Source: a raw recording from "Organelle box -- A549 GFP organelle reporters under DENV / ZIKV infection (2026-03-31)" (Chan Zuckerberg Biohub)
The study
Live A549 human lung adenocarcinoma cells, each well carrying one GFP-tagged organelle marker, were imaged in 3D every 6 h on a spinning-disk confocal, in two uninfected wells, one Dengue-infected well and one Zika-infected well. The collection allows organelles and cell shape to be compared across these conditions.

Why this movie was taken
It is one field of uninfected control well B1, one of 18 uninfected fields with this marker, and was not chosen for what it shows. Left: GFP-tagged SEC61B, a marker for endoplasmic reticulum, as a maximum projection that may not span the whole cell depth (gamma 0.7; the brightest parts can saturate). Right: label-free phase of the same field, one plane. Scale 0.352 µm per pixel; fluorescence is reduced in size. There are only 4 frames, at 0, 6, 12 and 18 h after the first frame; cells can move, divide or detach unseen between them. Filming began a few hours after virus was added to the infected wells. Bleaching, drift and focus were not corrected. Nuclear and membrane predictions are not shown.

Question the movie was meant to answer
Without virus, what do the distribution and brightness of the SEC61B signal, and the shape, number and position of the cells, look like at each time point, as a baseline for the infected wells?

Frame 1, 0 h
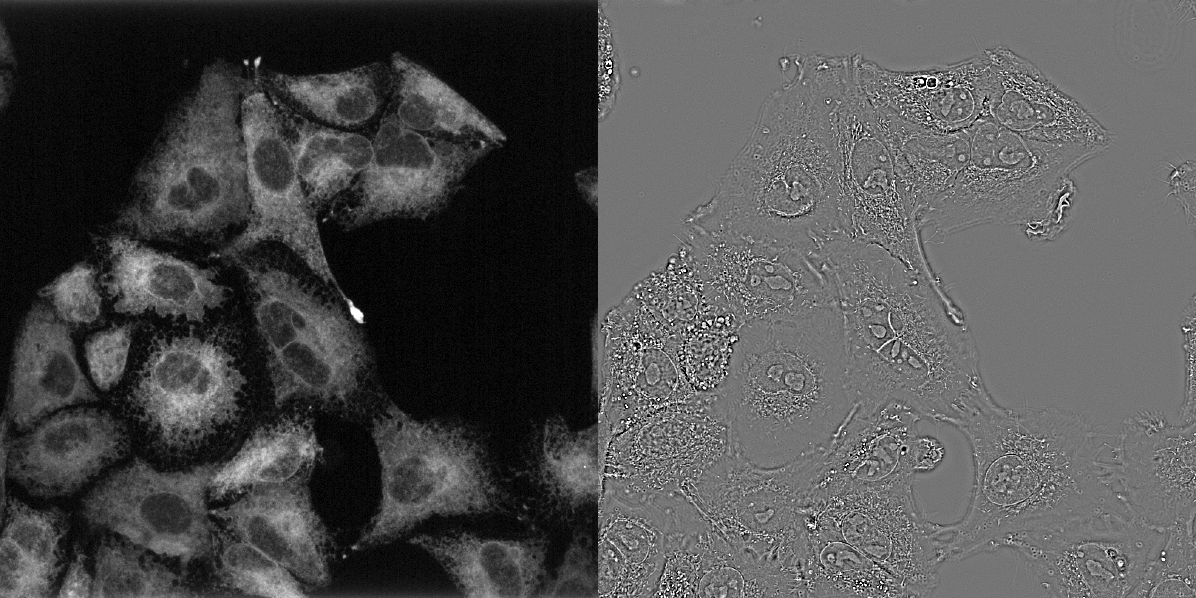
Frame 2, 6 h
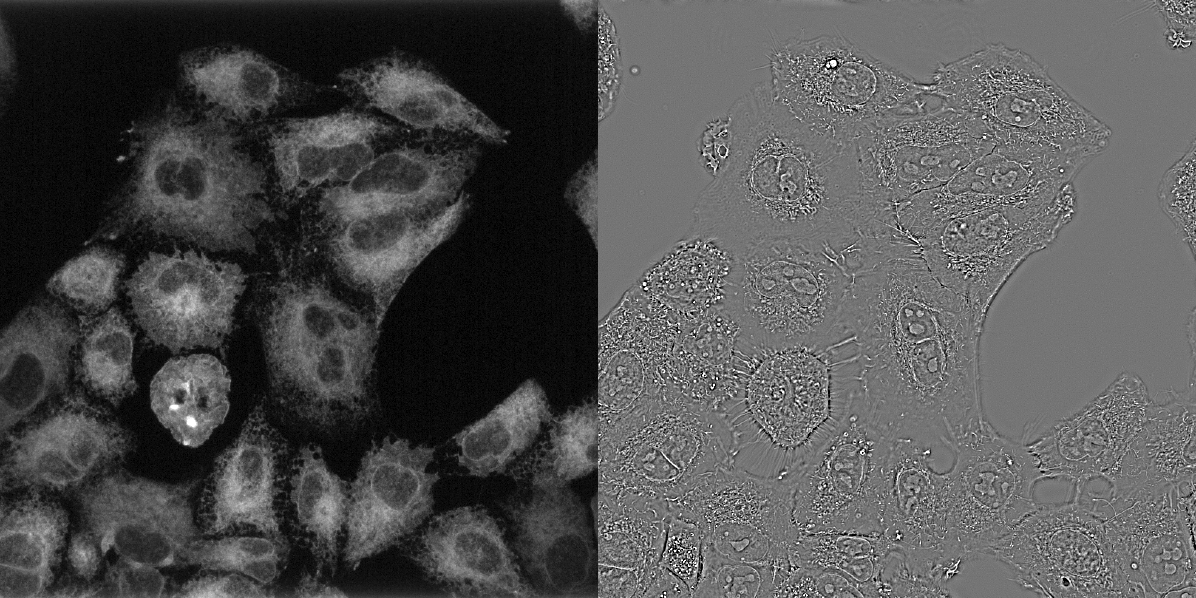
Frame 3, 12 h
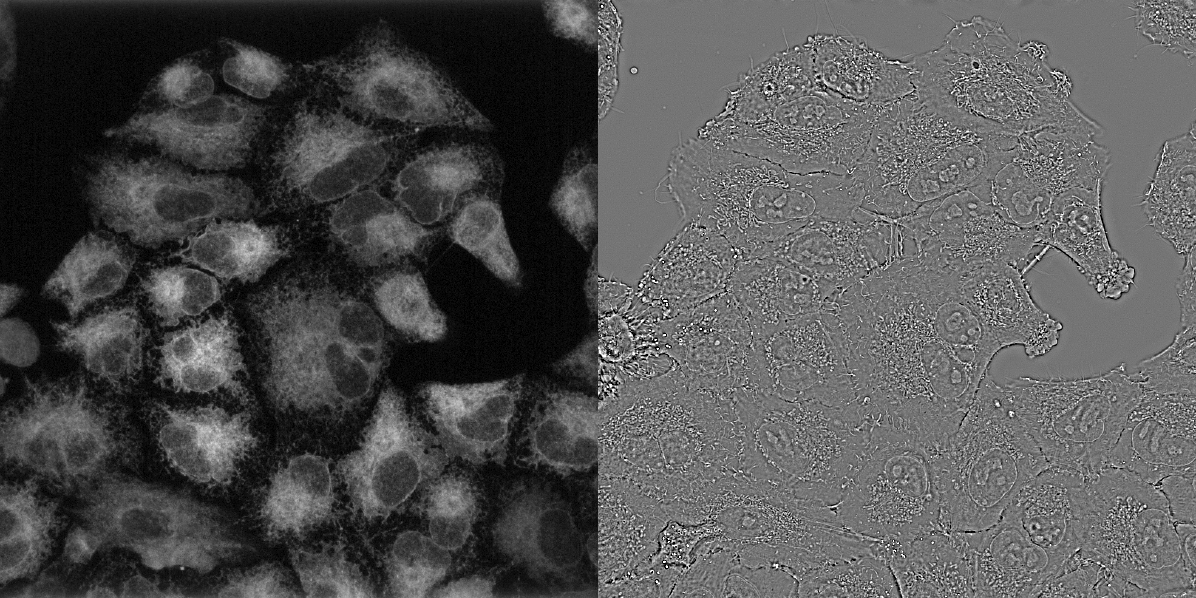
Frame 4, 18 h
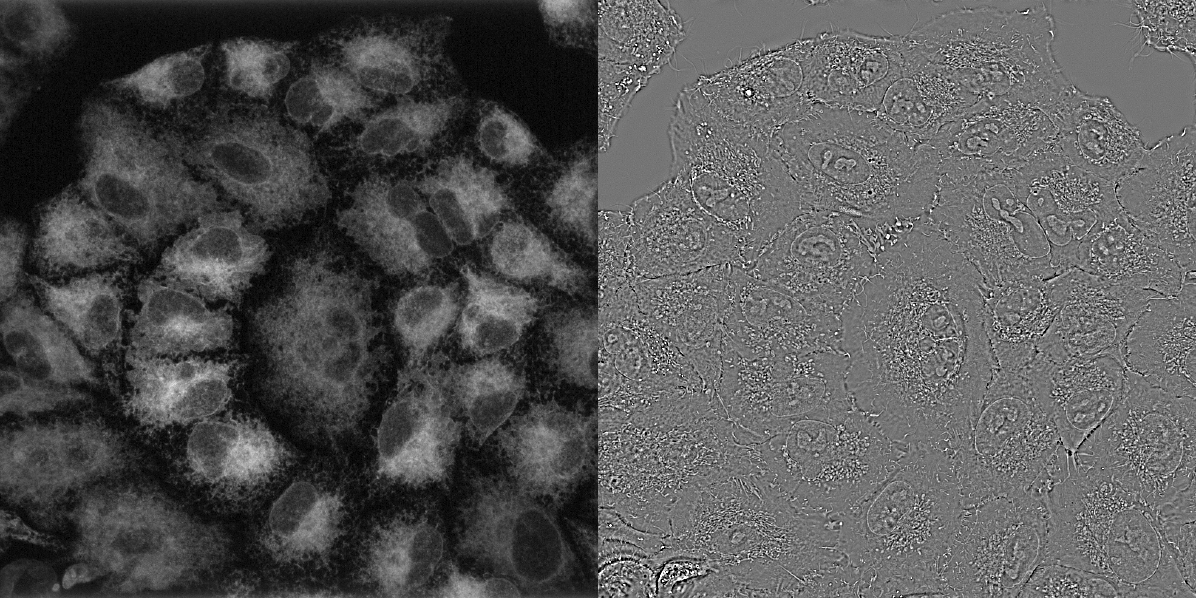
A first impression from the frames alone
A probable mitotic cell carries a few intense ER clumps in addition to paired ER-free pits. Seen: rounded-in margin, retraction fibres, a phase plate between two ER-free pits, and several SEC61B clumps far brighter than the surrounding ER. Known: ER is excluded from the spindle in other dividing cells. Spindle exclusion explains the pits but not the clumps. Inference: the clumps may be stacked mitotic ER, tag-driven organized ER from high expression, or stress. It is one cell in one frame, and saturation hides internal structure.

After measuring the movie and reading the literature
Bright ER clumps in one dividing uninfected cell
In one uninfected lung-cancer cell that appears to be dividing, four compact patches of the endoplasmic reticulum marker are about 2.5 to 3 times brighter than the rest of the cell; none is seen in its likely mother 6 h earlier or in its likely daughters 6 h later, and what they are made of cannot be told from these images.

Untested first: no DNA label, z-slices, second ER marker or electron microscopy is available, so neither mitotic stage nor clump structure is proven. The claim covers one cell in one frame, and 0 of 5 mitotic-looking cells in three other uninfected movies repeat it.

A dividing cell normally keeps its endoplasmic reticulum (ER) out of the spindle (PMC9066052). The cell at 6 h fits: compact, smooth-edged, ringed by retraction fibres, two ER-poor pits about 10 µm apart with a plate-like line between them in phase. Metaphase is the likely reading.

The clumps are real. Four patches of about 3 to 14 µm2 average 2.5 to 3 times the cell median; two are saturated, two are not. A maximum projection does not add overlapping layers, so ordinary ER over ordinary ER cannot make them, though a sheet standing upright in one optical section might contribute. Field brightness is steady.

They are unusual but not all measures say so. On the same disc the cell scores 2.90 (clipped) against 1.56 to 2.32 in the five comparison cells, yet a clump-free cell at 12 h scores 3.18 because the disc reaches past its edge, and whole-cell percentiles separate poorly. A ring test that resists edges is clearer: of six bright compact spots in 16 uninfected frames, four are these patches. It finds many in the Zika movie.

Following the cell in time is what the first reader lacked. The large flat cell at that spot at 0 h has no clump, and its footprint matches the retraction fibres. At 12 h four small bright cells form a column, none clumped, most simply two divisions. If the lower pair are daughters, the cell survived and the clumps lasted under 12 h, against a dying cell and stable tag-driven ER. The pits lie left-right but the pair up-down, so the lineage stays inferred.

The cause is open. Transient stacked ER is the best umbrella, about 45%. Misaligned chromosomes wrapped in ER are next at about 20%: one unsaturated patch has a slight central dip, but the strongest patches are saturated and one patch is at the cell edge. Stress whorls vanish within 6 h of stressor removal; organised ER from overexpression is possible; an aggregate or autofluorescence cannot be excluded. Uneven metaphase ER follows RTN4 loss.

No paper accompanies the data, and a limited search found no report of this exact appearance. New beyond PMC9066052 is only one cell's compact, apparently short-lived patches. The original z-stack and all 18 uninfected fields would settle much.

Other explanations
Misaligned chromosomes wrapped in ER layers (PMC9066052): about 20%. For: same marker, patches near the spindle, spontaneous in HeLa. Against: no dark core in profiles of the two strongest patches, but these are saturated, so a core could be hidden; (186,386) does dip from about 0.88 to 0.73 and back to 0.84, which is weak support; one patch is at the cell edge.
Tag- or expression-driven organised ER: about 12%. For: a locally bright cell. Against: no clump at 0 h or 12 h; brighter uninfected cells are bright throughout.
Stress whorls: about 10%. For: reversible within 6 h. Against: neighbours normal; no stress marker, so untested.
Fluorescent aggregate, autofluorescence or engulfed debris: about 8%. Against: no dense body in phase at the largest patch (26.7 against cell median 40), but phase is one plane; there is no second colour channel to test autofluorescence.
Dying cell: about 3%. Against: no blebs or fragments, no clumped corpse at 12 h.
Virus contamination: about 2%. Against: no spread by 18 h.
Projection overlap of ordinary ER as the first reader feared: rejected for summing; a vertically oriented sheet filling one optical section remains part of the 45%, since z-slices were not available.

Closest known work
Nearest: PMC9066052 (opened, passages): GFP-Sec61b; ER outside the spindle zone, misaligned chromosomes wrapped in three to four membrane layers, also spontaneously in HeLa. Same: marker, mitosis, local layered ER. Left as new here: compact bright patches, one at the cell edge, in a single A549 cell, apparently gone 6 h later; DNA not seen.
PMC8026990 (opened, passages): stress-induced whorls containing Sec61, up to 10 µm, gone 6 h after stressor withdrawal. Differs: drug-induced; no mitotic passage was returned.
PMC13337110 (opened, passages): RTN4 loss gives uneven metaphase ER in HeLa. Differs: knockout, calnexin stain, compact clumps not described in passages read.
PMC2737311 (opened, passages): organised smooth ER from overexpressed ER proteins, cites Sec61 fusions, also without overexpression. Differs: no mitotic case in passages read.
PMC6019657 (opened, passages): untagged or small-tagged Sec61b bundles ER and microtubules; RFP-tagged does not. Differs: bundles, not clumps.
PMC10754076 (opened, passages): Zika-driven ER clusters; relevant to infected wells.
PMC5021524 (abstract only): ER network becomes sheets in mitosis.

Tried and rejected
Summed overlap in the projection: rejected, a maximum projection does not add layers (established knowledge). Exposure change: foreground medians 0.194, 0.191, 0.187, 0.177 are stable. Whole-cell p99/median and the first local-median detector: not specific, edges and thin margins inflate them. Replaced by the ring test. The earlier whole-cell 3.46 against disc values was an unlike comparison; the like-for-like value is 2.90. Some automatic masks merged neighbours. Last search refused by quota.

